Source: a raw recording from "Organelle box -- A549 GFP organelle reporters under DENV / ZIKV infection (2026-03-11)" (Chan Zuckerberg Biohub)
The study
An imaging collection of live A549 human lung adenocarcinoma cells, each well carrying one GFP-tagged organelle marker, filmed in 3D on a spinning-disk confocal in two uninfected wells, a dengue-virus well and a Zika-virus well, so that organelles can be compared across conditions over time.

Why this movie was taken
It is one of nine fields of the dengue well C3 with GFP-tagged PNPLA2, a marker for lipid droplets; it was not chosen for what it shows. Left panel: GFP, a maximum projection that may not span the whole cell depth, reduced in size, gamma 0.7, fixed contrast; the brightest parts can saturate. Right panel: the same field in label-free phase, one plane. Four frames, at 0, 6, 12 and 18 h after the first; filming began a few hours after virus was added (exact delay and dose not given). 0.353 µm per pixel. No channel shows which cells are infected. Cells can move, divide or detach unseen between frames. Bleaching, drift and focus are uncorrected.

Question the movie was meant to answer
In a well given dengue virus, do the GFP-PNPLA2 signal and the cells' number, shape and arrangement change over 18 h, and if so how?

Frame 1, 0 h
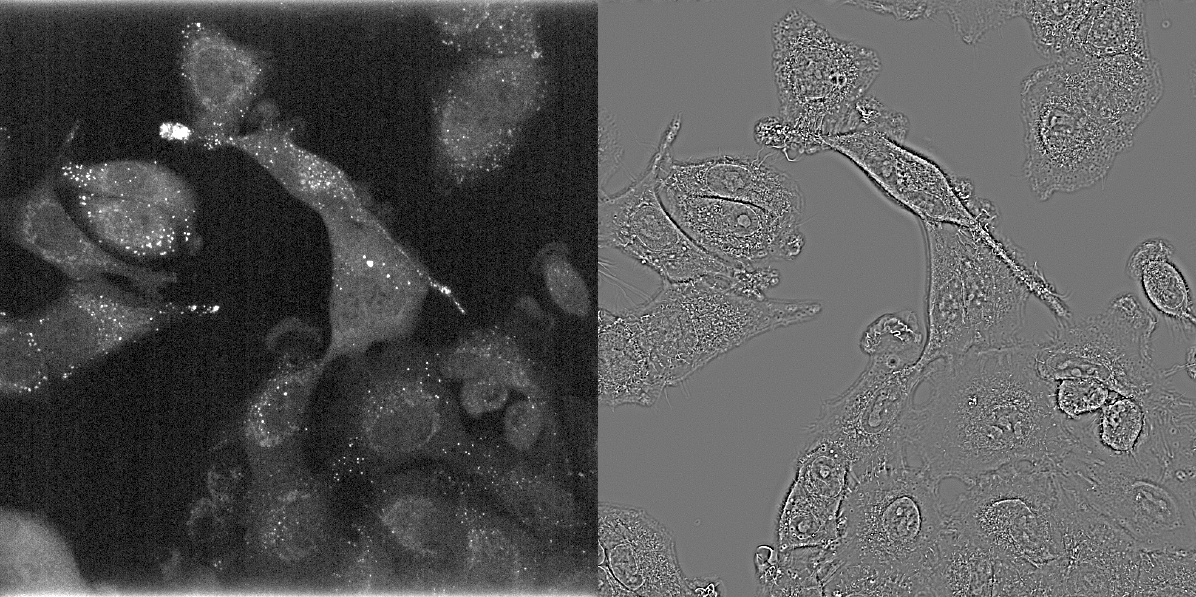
These A549 lung carcinoma cells store neutral fat in lipid droplets, and PNPLA2 (adipose triglyceride lipase) works at the droplet surface, cutting the first fatty acid from triglyceride to supply membranes, signalling or mitochondrial oxidation. The GFP tag therefore reports where the lipase sits, with puncta marking probable droplets and haze marking lipase spread through the cytoplasm; it does not measure fat content or lipolysis. Dengue virus replicates on remodelled ER, and in other work its capsid binds droplets while infection promotes their breakdown by lipophagy, although droplet gains are also reported. The movie asks whether this pool or the cells themselves change over 18 h.

At this point, a few hours after virus was added, most cells are spread and attached, some in a contiguous patch and others in loose groups with open substrate between them. Lipase puncta already vary from cell to cell: some cells hold many, while a broad neighbour of the spindle-shaped cell has mostly diffuse signal and a few large spots. Puncta also crowd into narrow process tips, perhaps carried there or left behind in retracting tails. Two compact, rounded cells on the patch could be recent daughters or detaching cells. Nothing here identifies infection, so this is a starting state rather than an uninfected baseline.

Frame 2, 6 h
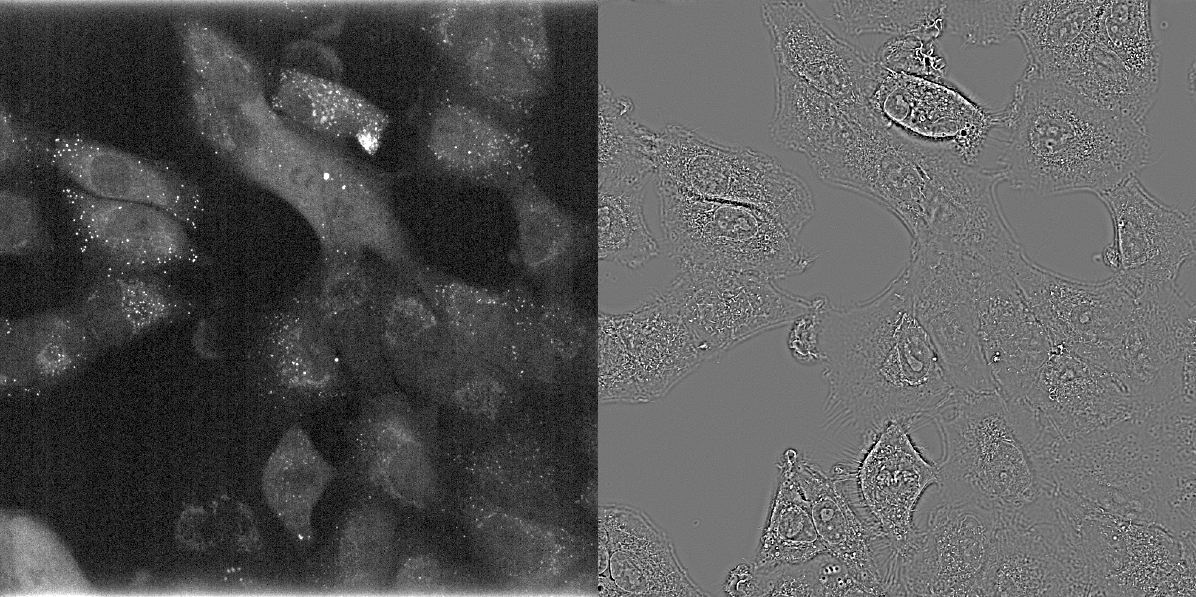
The cells are migrating and respreading rather than collapsing: the central cells have extended across formerly open substrate and now link the patch with the upper groups, raising cell cover from about 65% to 76% of the field. The spindle-shaped cell has probably pulled in its long processes, because a compact, puncta-rich cell with a similar dense lipase cluster at one end now lies beside the broad cell. Retraction would concentrate its droplets and thicken the cell, so its stronger signal need not mean more lipase or fat. In the patch, a diamond-shaped cell has drawn in onto many fine retraction fibres, so contraction is already part of the turnover here; it may be preparing to divide, but no clear mitotic figure shows.

In the lower left group, a narrow process has shortened, and many puncta now crowd in a compact patch in the cell body, perhaps gathered by microtubule transport. The seam-sharing pair keeps peripheral puncta, while the broad cell remains mostly diffuse with a few large spots. The two rounded cells are no longer evident; they may have respread or detached. Bright puncta are only about a sixth fewer, a dip the uninfected fields share, so ordinary motility explains these changes without widespread lipase loss or cell death.

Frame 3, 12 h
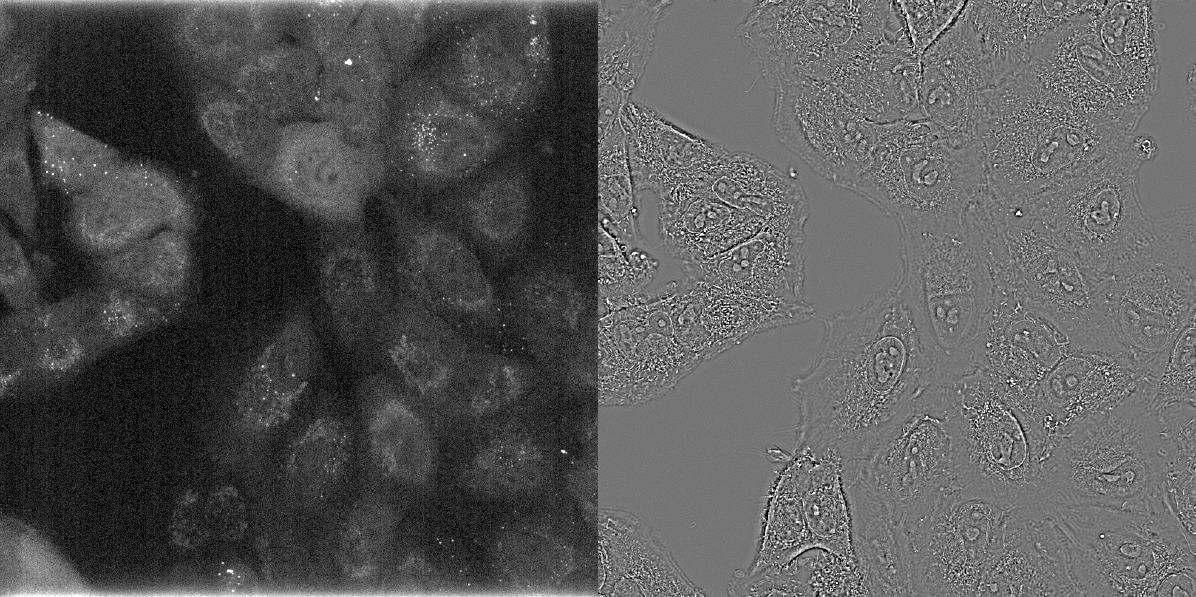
The cells keep spreading and closing ranks: the open substrate between the broad cell and its neighbours toward the right edge is now covered, so the central patch and upper groups form a nearly continuous sheet. Migration probably drives this, with division possible but not seen. The diamond-shaped cell is no longer contracted in the patch, so it probably respread or divided. A compact cell with strong diffuse lipase now occupies the broad cell's lower part, perhaps the same cell retracted or a daughter. The puncta-rich cell beside it is no longer identifiable; it may have respread, moved or detached.

The main change is in the lipase: bright puncta have halved since 6 h while diffuse signal inside cells holds steady. Where the seam-sharing pair lay there are now four nuclei, through division or neighbours moving in; the central cells are mostly diffuse, while a pointed cell with its own nucleus keeps bright puncta. A cell on the upper right has gathered puncta beside its nucleus, perhaps by microtubule transport. Droplet consumption, including dengue-induced lipophagy, or lipase release from droplets could thin puncta. Steady diffuse signal and equally sharp remaining puncta argue against bleaching or blur alone, and uninfected fields show no such fall. The sheet shows no widespread cell death.

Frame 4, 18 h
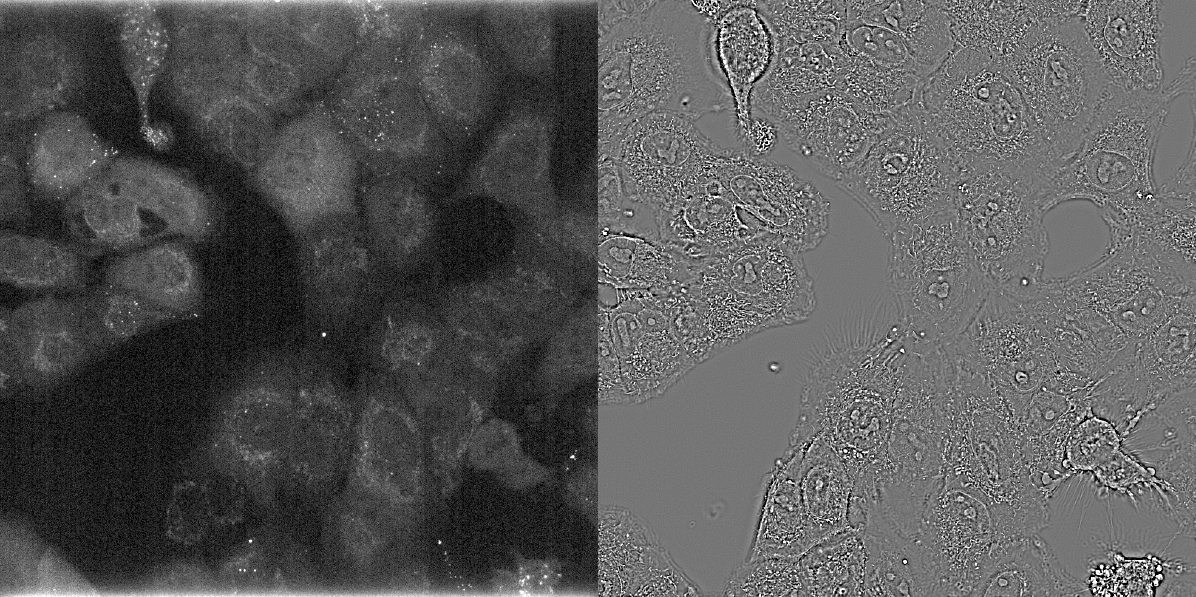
The sheet is being remodelled rather than simply coming apart: a smooth-edged hole now separates the upper-right cells and more substrate is bare at lower right, but other gaps have filled, and total cell cover still edges up from about 82% to 85%. At lower right, one cell has contracted to a compact body with spiky retraction fibres and holds few puncta. A coarse, granular rounded cell below is probably dying or detaching. A club-shaped cell with a knobbed tail now occupies the upper gap, perhaps migrating in or pulling loose. It and the granular cell are rich in lipase puncta, which shrinkage could concentrate. Similar tailed and granular cells occur in uninfected fields, so neither form points to virus.

In spread cells, puncta remain scarce and have thinned slightly further. The upper-right cell's juxtanuclear cluster has loosened into fewer, scattered spots, weakening any idea of lasting gathering. In the left group, a punctate cell above the former seam pair is probably the pointed cell, now rounder and still carrying puncta. Faint perinuclear, mesh-like lipase, possibly ER-associated, stands out in several cells, though some already showed it at 0 h. Droplet consumption, including viral lipophagy, fits, as does lipase leaving intact droplets; steady diffuse signal makes bleaching an unlikely sole cause. Most cells remain attached, and infection is still unproven.

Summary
PNPLA2 begins triglyceride breakdown at the lipid-droplet surface, so the GFP tag reports where the lipase sits: probable droplets as puncta, and cytoplasm or membranes as haze. At 0 h the cells formed a patch and loose groups, with puncta differing greatly between neighbours and crowding some process tips. By 6 h they had spread across open substrate, probably by migration, while a compact cell beside the broad cell carried dense lipase signal and a diamond-shaped cell contracted onto retraction fibres. By 12 h the central patch and upper groups formed a nearly continuous sheet with more nuclei in the field, and bright puncta had halved since 6 h. By 18 h a hole had opened among the upper-right cells, one lower-right cell had contracted, and a granular rounded cell was probably dying or detaching, yet total cover still rose slightly. Most spread cells then showed few puncta, with diffuse lipase unchanged. Droplet consumption or lipase leaving droplets could explain this shift, but cell identities are uncertain across six-hour gaps.

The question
Yes, both change, but only the lipase change separates this well from uninfected ones. Cell cover rises from about 65 to 85% of the field and nuclei become more numerous, although division and immigration cannot be separated. Three uninfected fields also fill in, and contracted or granular cells occur there too. Bright GFP-PNPLA2 puncta fall from 584 to 485, 241 and 216 at 0, 6, 12 and 18 h, mostly between 6 and 12 h, while median diffuse signal in cells stays level and remaining puncta are equally sharp. Two other dengue-well fields lose about half or more of their puncta over 18 h; the uninfected fields keep or gain them (96 to 129% of the start) despite comparable crowding. Bleaching, blur or crowding alone therefore explain it poorly, though signal outside the imaged depth cannot be excluded. The loss fits dengue-driven droplet breakdown, reported elsewhere (PMC3185800), but droplet gain is also reported (PMC2760139). Fields from one dengue well are not independent replicates and no marker shows infection, so this is an association, not proof.

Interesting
1. Lipase puncta concentrate in narrow tips at 0 h and in the club-shaped cell's knobbed tail at 18 h, and in process tips of uninfected cells too. Migrating cells may leave droplets in retracting tails, or even shed them, without needing virus. The pattern is clear, the mechanism a guess; minute-scale imaging with a neutral-lipid dye and a membrane marker would test it.

2. Puncta thin while diffuse lipase stays level, so the tagged protein is probably not lost but moves off droplets or loses the droplets it sat on. Perinuclear mesh is easier to see at 12 to 18 h, but some cells show it at 0 h, and uninfected cells show it alongside many puncta, so it does not by itself mark droplet loss. In other work, lipase blocked on its way to droplets collects at ER export sites (PMC3138737). Confidence is good for the thinning and low for the cause; an ER marker, a lipid dye, oleate feeding and lipophagy inhibitors in infected and mock wells would test it.

3. In the left group at 18 h, a crescent without GFP has appeared since 12 h beside a rounded, lipase-positive body with its own nucleus, within or beside a larger cell. It could be a cell-in-cell structure, a vacuole or simply a gap opening between neighbours. Confidence is low; a membrane dye with full z-stacks would distinguish these.

